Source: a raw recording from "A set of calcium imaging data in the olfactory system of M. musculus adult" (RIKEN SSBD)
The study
In vivo two-photon GCaMP imaging of adult mouse olfactory sensory neurons, their axon terminals in bulb glomeruli, and mitral/tufted cells, comparing activity during nasal airflow and during odors at several dilutions.

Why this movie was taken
It is one trial of many, not chosen for its content. A tracheotomized mouse gets artificial sniffing (one cycle per 0.6 s, inferred) and a 12 s exposure to valeraldehyde 1:100 (odor and dilution inferred from the file label). GCaMP3 reports calcium in mitral/tufted cells, probably their dendrites in glomeruli (inferred). Odor onset was not recorded; about 55 s is inferred, giving an end near 67 s. Both panels show the same 410 x 24 µm strip. Top: fluorescence in gray. Bottom: dF/F against the 48-53 s mean; black no change, red to yellow to white increases, blue to cyan decreases. Frames are 0.104 s apart, each the mean of 3 scans, covering 48.0-75.8 s of an 81 s recording. The dF/F is blurred by 4 µm; there is no correction for motion, bleaching or detector offset. No clock is printed.

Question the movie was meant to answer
Does mitral/tufted calcium in this strip change around the odor exposure or with the sniff cycle, and if so where, when and in which direction?

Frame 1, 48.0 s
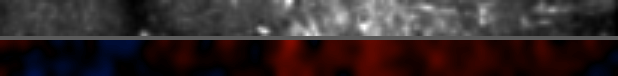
Mitral and tufted cells, the output neurons of the olfactory bulb, are at rest before the odor, under airflow alone. Each typically sends one apical dendrite into a glomerulus, where olfactory sensory axons sharing one receptor type release glutamate onto it, while periglomerular and other local interneurons restrain it. Excitation opens calcium channels and NMDA receptors, and GCaMP3 reports the calcium that enters, lagging it by tenths of a second. The strip probably crosses several glomeruli: bright, finely textured processes look like a dense dendritic tuft, and a dimmer, smoother patch is set apart by a dark gap, perhaps a blood vessel or glomerular border. Brightness here reflects sensor expression and focus as well as calcium.

Some sensory neurons also respond to the mechanical force of airflow, so the 0.6 s sniffs alone may drive these cells; valeraldehyde should then add excitation in some glomeruli and inhibition in others. At this moment the bright tuft region sits weakly above its 48–53 s mean, while much of the dim patch sits slightly below it. That split could be a sniff-phase difference between glomeruli, but one frame cannot separate it from spontaneous activity, slight tissue movement or early bleaching.

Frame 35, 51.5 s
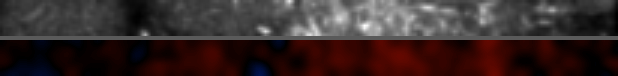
Mitral/tufted dendrites in the bright tuft already pulse with the sniffs, while no lasting calcium change builds over these 3.5 s. Their signal rises and falls about every 0.6 s, from 4–10% above to 6–11% below the 48–53 s mean, so views one sniff apart all catch the same phase. Airflow probably excites sensory neurons mechanically, their glutamate depolarizes the tuft, and calcium falls again before the next sniff; sensory axons, mitral and tufted cells are known to lock to sniffing without added odor (PMC7378796). Both halves of the tuft swing together, and their processes brighten in place with about 0.1 µm of sideways jitter, which favors calcium over movement, although a uniform axial shift is not excluded.

The dim dendrites between the dark gap and the tuft follow weakly, by only 2–5%, and peak slightly later. Beyond the gap any rhythm is near the noise, so the initial dip there was probably noise. These unequal swings argue against the whole strip moving and suggest that neighboring glomeruli differ in airflow drive.

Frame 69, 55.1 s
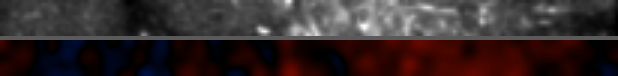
The bright tuft's mitral/tufted dendrites keep the same sniff-locked pulses up to the inferred odor onset, with no odor response yet. Each cycle still runs from a few percent, up to 9%, above the 48–53 s mean to 5–12% below it, and no sustained trend builds across sniffs; a weakly positive view is simply a pulse top. The steady rhythm fits airflow drive repeating with every inhalation, each calcium rise being cleared before the next. Bleaching would instead lower the tops and troughs progressively, and no such slide is seen.

The dendrites between the dark gap and the tuft keep pulsing weakly, by 2–5%, and slightly later than the tuft. Beyond the gap, the signal stays within about 4% of its mean with no lasting sign, so the patchy negative views there do not indicate inhibition. No odor effect is expected yet anyway, since valeraldehyde must first reach the epithelium and GCaMP3 lags.

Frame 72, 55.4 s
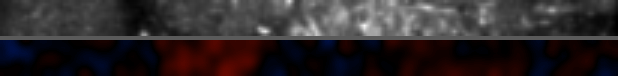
A glomerulus-sized group of mitral/tufted dendrites between the dark gap and the bright tuft may be starting to respond, just after the inferred odor onset. At 55.4 s its calcium signal rises to about 8% above its mean, evenly over about 70 µm, and stops near the gap and the tuft edge, while the tissue beyond the gap stays mixed. Shared glutamate input from one receptor type would produce such a bounded rise, so these are probably separate glomeruli. It exceeds this group's usual sniff swing of 2–5% but appears in only one time point, so a spontaneous or airflow-driven rise remains possible.

The bright tuft completes another sniff pulse: its signal weakens from 55.1 s, falls to or below its mean by 55.3 s and turns upward by 55.4 s. A fall spread over 0.2 s suits GCaMP3, whose calcium-release rate at body temperature implies a half-time near 0.13 s (PMC4630588), so focus movement need not be invoked. This trough is shallower than the earlier ones, perhaps because new input arrives early in the cycle.

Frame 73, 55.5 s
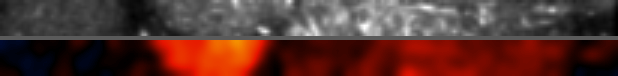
The mitral/tufted dendrites between the dark gap and the bright tuft are now clearly excited. Within 0.1 s their faint calcium rise becomes the strongest signal so far, and the raw fluorescence brightens while the processes stay in place, so tissue movement is an unlikely cause. The rise fills about 80 µm with a rounded outline and sharp edges, as expected if one glomerulus receives synchronous glutamate from sensory neurons sharing a receptor. External tufted cells and glutamate spillover probably help recruit its dendrites together.

The bright tuft also rises, later and more weakly, beyond its earlier positive phases and most strongly in its far half; it may hold more than one glomerulus with lower odor sensitivity. Tissue beyond the gap hardly changes, so this is not a strip-wide brightening. The timing favors the first odor-laden inhalation over ordinary airflow drive, though a spontaneous burst is excluded only if the rise lasts or repeats with later sniffs.

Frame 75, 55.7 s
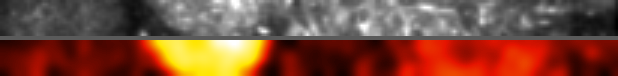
The mitral/tufted dendrites between the dark gap and the bright tuft keep accumulating calcium, as expected if odor-driven glutamate and spiking outlast the first volley. The rise is steep to 55.6 s and then slows and spreads more evenly. Its flank facing the tuft leads, around a process that also brightens in the raw fluorescence, while the other flank catches up. That flank may hold earlier-firing cells, perhaps tufted, or denser input. The outline barely widens, so the excitation intensifies within one glomerulus and does not invade its neighbors.

The bright tuft now divides more clearly: its far half climbs to nearly 30% in two patches, while its near half, beside the strongest responder, stays near 10%, about the top of its ordinary sniff swing. This supports separate glomeruli with different receptor input; local interneurons could be holding the near half down, but no drop shows it. Beyond the gap, a widespread rise appears at 55.7 s. At about 14% it is several times the pre-odor flicker there, so a second group of dendrites is probably beginning to respond.

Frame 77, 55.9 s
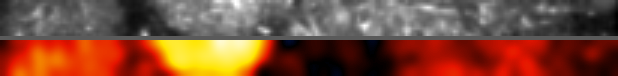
The second group of mitral/tufted dendrites, in the dim patch beyond the dark gap, is now clearly part of the response, having started about 0.2–0.3 s after the strongest glomerulus. Its calcium doubles between 55.7 and 55.8 s and is still climbing at 55.9 s, while fine processes brighten in the raw fluorescence. The gap rises less, and the strongest glomerulus is no longer climbing, so scattered light is a poor explanation. The delay could reflect sensory input arriving later in the sniff, a less sensitive receptor reaching threshold as odor builds up in the mucus, or slower escape from local inhibition; onset latency is known to depend mainly on the glomerulus in local interneurons too (PMC6397951).

The strongest glomerulus peaks at 55.8 s and then loses about a tenth of its signal by 55.9 s, as if its first sniff volley has passed and clearance briefly exceeds calcium entry. The bright tuft's far half weakens, and its near half sinks toward its mean, about one sniff after its 55.3 s dip. That fits sniff-locked drive, though inhibition from its active neighbor could contribute.

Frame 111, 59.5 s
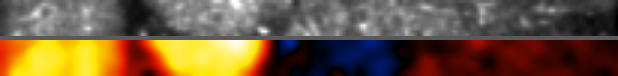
Two glomeruli now hold strong excitation through about six sniffs, with every inhalation still visible as a pulse. The first responder swings between roughly 80–95% in its troughs and 115–133% at its peaks, so sensory glutamate keeps arriving in sniff-timed volleys and calcium never clears in between. Its peaks ease from 133% to about 115% by 59.3 s, suggesting mild sensory or synaptic adaptation. The dendrites beyond the dark gap climb steeply until 56.5 s and then pulse about half a cycle, 0.3 s, after the first responder, with their average starting to slip from about 58 s. That lag matches their late onset, so a later sniff phase of the input, or slower escape from inhibition, can explain the delay without a less sensitive receptor.

The bright tuft is driven more weakly. Its far half peaks near 46% between 56.2 and 56.9 s, then fades while continuing to pulse above its mean. Its near half also rises on average for the first two seconds, then returns close to baseline, still swinging about 10% above and 5–8% below its mean. Single low views there are sniff troughs, so no net suppression is shown.

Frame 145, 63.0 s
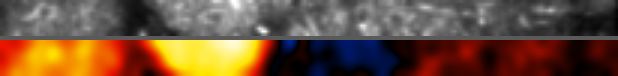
The two excited glomeruli now part ways: averaged over sniffs, mitral/tufted dendrites beyond the dark gap lose about a quarter of their calcium signal, while the first responder loses only about a tenth. The decline continues one already under way before 59.5 s, and peaks fall from about 90% to 75% but stay well above baseline. Odor is probably still present, and the slower fall next door argues against a collapsing odor supply. That glomerulus's sensory neurons may be adapting faster, as reduced sensory input is known to contribute to bulbar habituation after prolonged odor (PMC4585128), or periglomerular cells may be reducing glutamate release through presynaptic GABA-B receptors. Strong GCaMP3 saturation is unlikely to hide adaptation in the first responder, because its signal still swings with each sniff from about 65–80% to over 100%. The two glomeruli remain roughly half a cycle apart.

The bright tuft's near half pulses symmetrically, about 11% above to 8% below its mean, with an average close to baseline, so there is no sustained suppression. Its far half also pulses but stays above its mean, averaging about 12–17%, as expected of weak continuing odor drive.

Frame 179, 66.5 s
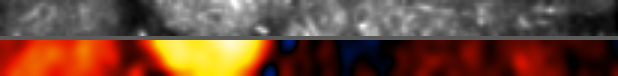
The two excited glomeruli keep diverging while odor is probably still present. The mitral/tufted dendrites beyond the dark gap lose another fifth or so of their average calcium, and their pulses shrink from about 78% to 61% at the peaks. The first responder is now nearly steady, swinging from about 60% to 95–100% with each sniff. A uniform fall in odor supply would not easily spare it, so local adaptation or presynaptic inhibition still fits best. The pulses beyond the gap reach their tops about 0.3 s after those of the first responder, so one glomerulus empties while the other fills; such stable offsets probably reflect different odor latencies in their sensory neurons or different local inhibition.

The bright tuft pulses too, peaking about 0.12 s before the first responder. Its near half swings evenly about a mean near baseline, so its rises at 64.1 and 65.9 s and lows at 63.7 and 65.5 s are alternating sniff phases, not waxing and waning suppression. Its far half stays above its mean on average, by about 11%. Opposite movements of neighboring glomeruli within one cycle cannot come from a uniform tissue shift.

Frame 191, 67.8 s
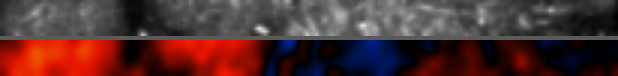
The most excited glomerulus, between the dark gap and the bright tuft, now loses its drive, probably because odor is leaving the nose near the inferred 67 s end. Its last large sniff pulse peaks near 67.1 s at about 94%; the next one does not come, and calcium drains through half that level by 67.6 s to about 22% at 67.8 s. The bright tuft pulses normally at 67.6 s, so sniffing has not stopped and only the odor-driven volley is missing. Sensory glutamate release has probably dropped, letting pumps and exchangers clear calcium; inhibition after the strong response could add.

The glomerulus beyond the gap peaks last near 67.5 s, when the first responder is already falling, and then halves by 67.8 s. It therefore loses its drive about 0.3 s later, the same lag its pulses showed during the odor. A later sniff phase is enough to explain why it still looks strong, without slower odor release by its receptor or persistent local excitation.

The tuft's near half falls to its usual trough at 67.4 s and recovers within 0.2 s, as in earlier cycles.

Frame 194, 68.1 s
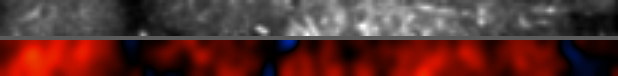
The first responder's mitral/tufted dendrites keep losing calcium, which supports loss of odor drive. Their signal halves from about 22% at 67.8 s to a weak, patchy 11% by 68.1 s, so clearance outpaces entry. The glomerulus beyond the dark gap pauses in its fall, holding about 32% through 67.9 s and easing to 26% by 68.1 s. The pause comes near the time its next, late sniff pulse is due, so a remnant of odor may still release some glutamate there.

The bright tuft reaches its trough below its mean at 67.9–68.0 s, about one sniff after its 67.4 s dip, then rises almost everywhere within 0.1 s. This is its familiar sniff cycle, with a fast upstroke from a synchronous airflow-driven volley. The near half joins fully, as it has throughout, and the first responder does not share the upswing, so this is not a strip-wide brightening. Jumps of this size have come with every sniff while the processes stayed in place, which makes calcium more likely than focus movement, though a small axial contribution is possible.

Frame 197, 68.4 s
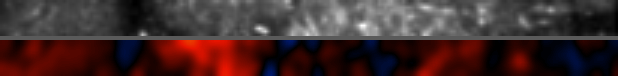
The mitral/tufted dendrites beyond the dark gap now lose most of their remaining excitation, falling steadily from about 26% at 68.1 s to 9% by 68.4 s. No new pulse interrupts the fall, so this is more than their sniff rhythm: effective odor drive has largely ended there, following the first responder by only a fraction of a sniff. That limits how much slower odor release or local persistence is needed.

The first responder instead begins a small rebound from 68.2 s, regaining a weak-to-moderate, glomerulus-wide signal of about 19% by 68.4 s. Having missed one volley, it again follows an inhalation. Residual odor probably re-excites its sensory axons; airflow drive or recovery from inhibition that followed the strong response could also contribute.

The bright tuft's pulse peaks near 68.2 s, ahead of the first responder, and fades, its near half returning to about its mean. Three neighboring groups falling, rising and turning over at different times argue strongly against uniform focus movement, though uneven tissue motion remains possible.

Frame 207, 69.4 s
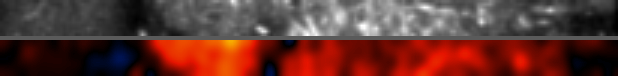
The first responder's mitral/tufted dendrites recover their sniff pulses at a much lower level than during the odor, when similar pulses rode on a large standing signal. Calcium falls to a weak excess of about 10% by 68.7 s, jumps glomerulus-wide to 36% at 68.9 s, eases to 18% through 69.3 s and returns to 36% by 69.4 s, still rising. After the missed volley near 67.6 s and the small one at 68.3 s, each inhalation therefore seems to excite them more. Residual odor probably still releases glutamate, and inhibition left by the strong response may be wearing off; airflow alone drove only 2–5% swings here before the odor, so it is unlikely to suffice without raised excitability.

The glomerulus beyond the dark gap settles to within a few percent of its mean, so its drive has ended.

The bright tuft also pulses, dipping near 68.5 and 69.1 s and rising at 68.7 and 69.3 s, ahead of the first responder by a little over 0.1 s. Its near half now peaks higher, at 15–18%, than late in the odor, which could reflect release from lateral inhibition. Rapid rises followed by slower falls suit calcium.

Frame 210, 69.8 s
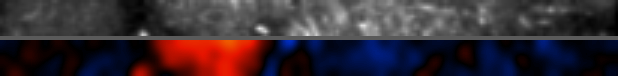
The bright tuft's mitral/tufted dendrites finish their sniff pulse and lose calcium together, while the first responder peaks later and then follows them down. The tuft fades stepwise from about 20% at 69.3–69.4 s to slightly below its mean by 69.8 s, with its processes still in place. This graded fall over nearly 0.4 s suits calcium clearance between inhalations. The small undershoot needs no special inhibition, since the mean spans all sniff phases; lateral inhibition from the active neighbor could still deepen it.

The first responder peaks at 69.6 s, at about 42%, and falls to 25% by 69.8 s, so it again lags the tuft. That peak is the highest since the odor drive failed, higher than the one before it, so each inhalation has regained effect over several sniffs. Recovery from inhibition or from calcium-dependent depression of its inputs could do this. Enough calcium remains at 69.8 s that the next volley will arrive before it has cleared.

Beyond the dark gap, the dendrites flicker around their mean, which supports an ended odor response.

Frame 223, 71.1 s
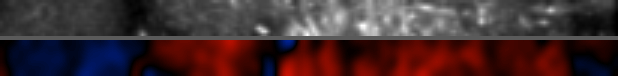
The first responder's mitral/tufted dendrites keep pulsing with the sniffs, but on a slowly weakening drive. Their calcium peaks near 70.1–70.2 s at about 36% and again, lower, near 70.7 s, while the dips at 69.9–70.0, 70.5 and 71.1 s sink from 20% to 12%. Some excess remains even in the dips, probably because each pulse arrives before the last is cleared. The decline fits residual odor being washed out of the mucus, or post-odor excitability fading.

The bright tuft rises above its mean at 70.0, 70.5–70.6 and 71.1 s, a little over 0.1 s before the first responder's peaks. That repeated offset supports different sniff phases, perhaps fast airflow drive in the tuft and slower odor drive next door. Its fall after 70.6 s takes about 0.3 s, which GCaMP3 can follow.

Beyond the dark gap, the dendrites drop below their mean from about 70.3 s and settle near 4–6% under it, with no sniff pulse. A step that levels off within half a second, while neighbors keep their signal, looks more like post-odor suppression or loss of ongoing input than bleaching, though slow local drift is not excluded.

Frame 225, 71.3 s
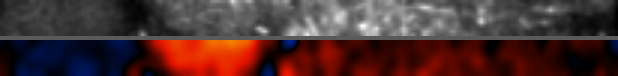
The first responder's mitral/tufted dendrites fire another sniff pulse, about 0.6 s after their 70.7 s peak, probably because a new inhalation makes their sensory axons release glutamate together. Calcium climbs across the whole glomerulus from about 12% at the 71.1 s dip to 22% at 71.2 s and 34% at 71.3 s. Its center and the flank facing the tuft are slightly ahead of the flank toward the gap, as at odor onset, and the processes brighten in place, so movement is an unlikely cause. The upstroke is about as large as the pulse near 70.2 s, so each volley is still effective even though the dips have deepened. Whether residual odor or airflow alone powers it remains open.

The bright tuft peaks near 71.2 s and is already easing at 71.3 s while its neighbor is still rising, repeating their phase offset. Beyond the gap, the dendrites stay shallowly below their mean without joining the pulse, so strip-wide brightening is excluded.

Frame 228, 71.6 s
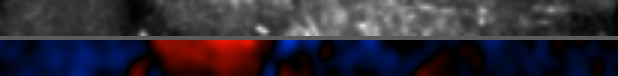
The first responder's mitral/tufted dendrites now clear the calcium from their latest sniff pulse, probably because glutamate release pauses between inhalations while pumps and exchangers keep working. Their signal eases from 34% to 29% by 71.4 s, then falls across the whole glomerulus to about 14% by 71.6 s. This graded fall, with the processes in place, suits GCaMP3 decay. The fall is nearly even from flank to flank, as expected if the dendrites share one input and stop receiving it together.

The bright tuft reaches its mean by 71.4 s and sits mostly below it at 71.5–71.6 s, before its neighbor has emptied. This again places it earlier in the sniff cycle; lateral inhibition could deepen the trough.

Beyond the gap, the dendrites have stayed about 4–7% below their mean for two sniffs, since about 70.3 s, and show no pulse of their own. The dip is therefore not just one sniff phase. Post-odor suppression fits a sustained, non-rhythmic low better than strip-wide bleaching, since both neighbors stay at or above baseline on average, but local drift is not ruled out.

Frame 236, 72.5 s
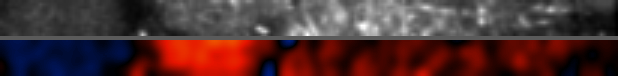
The first responder's mitral/tufted dendrites complete one more sniff pulse and top another, with calcium peaking near 71.9 s and again, slightly higher, at about 72.5 s, one 0.6 s cycle apart. Each peak rises across the whole glomerulus within about 0.2 s and drains more slowly, as expected when a synchronous glutamate volley is followed by calcium clearance. These peaks, about 25% and 30%, lie below the 34–36% of the pulses near 70.2 and 71.3 s, so the drive is fading slowly despite unequal single pulses. Even the troughs at 71.7 and 72.3 s stay above the 48–53 s mean. Ordinary airflow drive should swing around that mean, so residual odor or lasting post-odor excitability probably adds to it.

The bright tuft rises at 71.7–71.8 and 72.4–72.5 s and sinks at 72.2 s, again leading its neighbor by a little over 0.1 s. The repeated lead fits earlier airflow input, and a rigid focus shift would not produce a stable offset between adjacent glomeruli.

Beyond the gap, the dendrites stay shallowly below their mean with no clear rhythm, which suits suppressed or absent input, though local drift is not ruled out.

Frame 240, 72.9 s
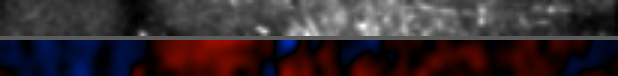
The first responder's mitral/tufted dendrites finish another sniff pulse and clear its calcium. Their signal tops out at 72.5–72.6 s, near 31%, then drains across the glomerulus to a weak excess of about 12% by 72.9 s, with all parts falling nearly together. This trough also stays above the 48–53 s mean, so residual odor or lasting excitability remains likely.

The bright tuft fades stepwise over 0.3 s to below its mean in both halves by 72.8 s, one cycle after its 72.2 s trough, then rebounds within 0.1 s while its neighbor is still emptying. A slow fall and fast rise suit calcium clearance followed by a new airflow-driven volley, and the opposite directions in adjacent glomeruli rule out strip-wide brightening and make a uniform focus shift a poor explanation.

Beyond the gap, the dendrites flicker at or shallowly below their mean, without a pulse.

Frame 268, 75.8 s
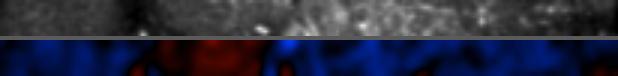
The mitral/tufted dendrites keep pulsing with the sniffs, and the first responder slowly loses its residual excitation. Its pulses shrink from about 28% at 73.1 s to 22–24% near 74.3–74.9 s and 19% at 75.5 s, and its troughs from 12% at 72.9 s to 6% at 75.3 and 75.8 s. Matching phases four cycles apart agree: its calcium is weaker at 75.3 than at 72.9 s and at 75.8 than at 73.4 s, while the bright tuft nearly repeats itself. Lingering odor or excitability is therefore probably fading but not gone, since moderate pulses persist more than 8 s after the inferred odor end and are still larger than those airflow gave before it.

The tuft swings from about 15% above to 5–8% below its mean every sniff, so airflow drive continues much as before the odor. The dendrites beyond the gap stay about 5% low at every phase without sinking further and without a sniff pulse. A flat low in one glomerulus fits post-odor suppression or lost ongoing drive better than bleaching. Overall, odor excited two glomeruli strongly and the tuft's far half weakly for about 12 s, on top of a sniff rhythm that preceded and outlasted it.

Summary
Mitral and tufted cells carry the olfactory bulb's output. In each glomerulus, their dendrites receive glutamate from sensory axons sharing one receptor type, while local interneurons restrain them; GCaMP3 reports the resulting calcium. The strip probably crosses at least three glomeruli.

Under airflow alone (48–55 s), the bright tuft pulsed every 0.6 s, by roughly 8–10% either side of its mean; the dendrites between the dark gap and the tuft followed weakly, and those beyond the gap hardly at all. From 55.4–55.5 s, the dendrites beside the tuft became strongly excited within sharp, glomerulus-like borders. Those beyond the gap joined at 55.7 s. Both pulsed with every sniff on a raised level. The first responder's sniff average fell by about a third by 67 s, while the other's fell by about half. The tuft's far half rose and then faded without reaching baseline during the odor; its near half rose briefly and then swung around baseline.

At the inferred odor end, the first responder missed a volley near 67.6 s, then regained smaller pulses that peaked near 69.6 s and slowly shrank. The dendrites beyond the gap fell to baseline by about 69 s, then settled about 5% below it from 70.3 s, without a sniff pulse.

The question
Yes, for both parts. Calcium rises around the inferred odor exposure in two glomeruli (55.5–55.9 s) and more weakly in the tuft's far half. The near half is not suppressed on average; its low views are sniff troughs. The one sustained decrease follows the odor, beyond the gap (71.1, 75.8 s). It stays flat, recurs in three repeat trials that each start from a normal baseline, and comes with loss of that glomerulus's weak sniff rhythm, so reduced input or suppression is likelier than bleaching.

A 0.6 s sniff rhythm is present before, during and after the odor in the tuft and first responder. Beyond the gap it is strong only during the odor. Processes stay in place and neighboring glomeruli peak at different phases, so rigid tissue movement is a poor explanation, though some axial movement cannot be excluded. Without recorded odor and sniff times or a blank trial, causes and exact latencies stay inferred.

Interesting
First, glomeruli keep fixed sniff phases. During the odor, the tuft peaks first, the first responder about 0.12 s later, and the dendrites beyond the gap a further 0.3 s later. That 0.3 s matches their later onset and later offset, so timing of input within the sniff may explain both without a less sensitive receptor. Before odor, the first responder lagged the tuft by only about 0.05 s. I am confident of the lags, which repeat across trials, but not of whether sensory latency or local inhibition sets them. Recorded airflow and sensory-axon imaging would test it.

Second, the dendrites beyond the gap lose response faster than the first responder. Sensory adaptation, known to contribute to bulbar habituation (PMC4585128), or presynaptic inhibition could do this; the visible sniff pulses make strong GCaMP3 saturation unlikely. Several dilutions and local GABA-B block would help.

Third, after odor the first responder skips a volley while the tuft keeps pulsing, then recovers over about three sniffs and still pulses at 75.5 s. The tuft's near half also rises by several percent at 68–70 s. Inhibition that outlasts the response in one glomerulus and is released in its neighbor could explain this, as could retained odor. My confidence in the pattern is high, in either cause low. An odor sensor, blank trials and stopping airflow at odor offset would help.

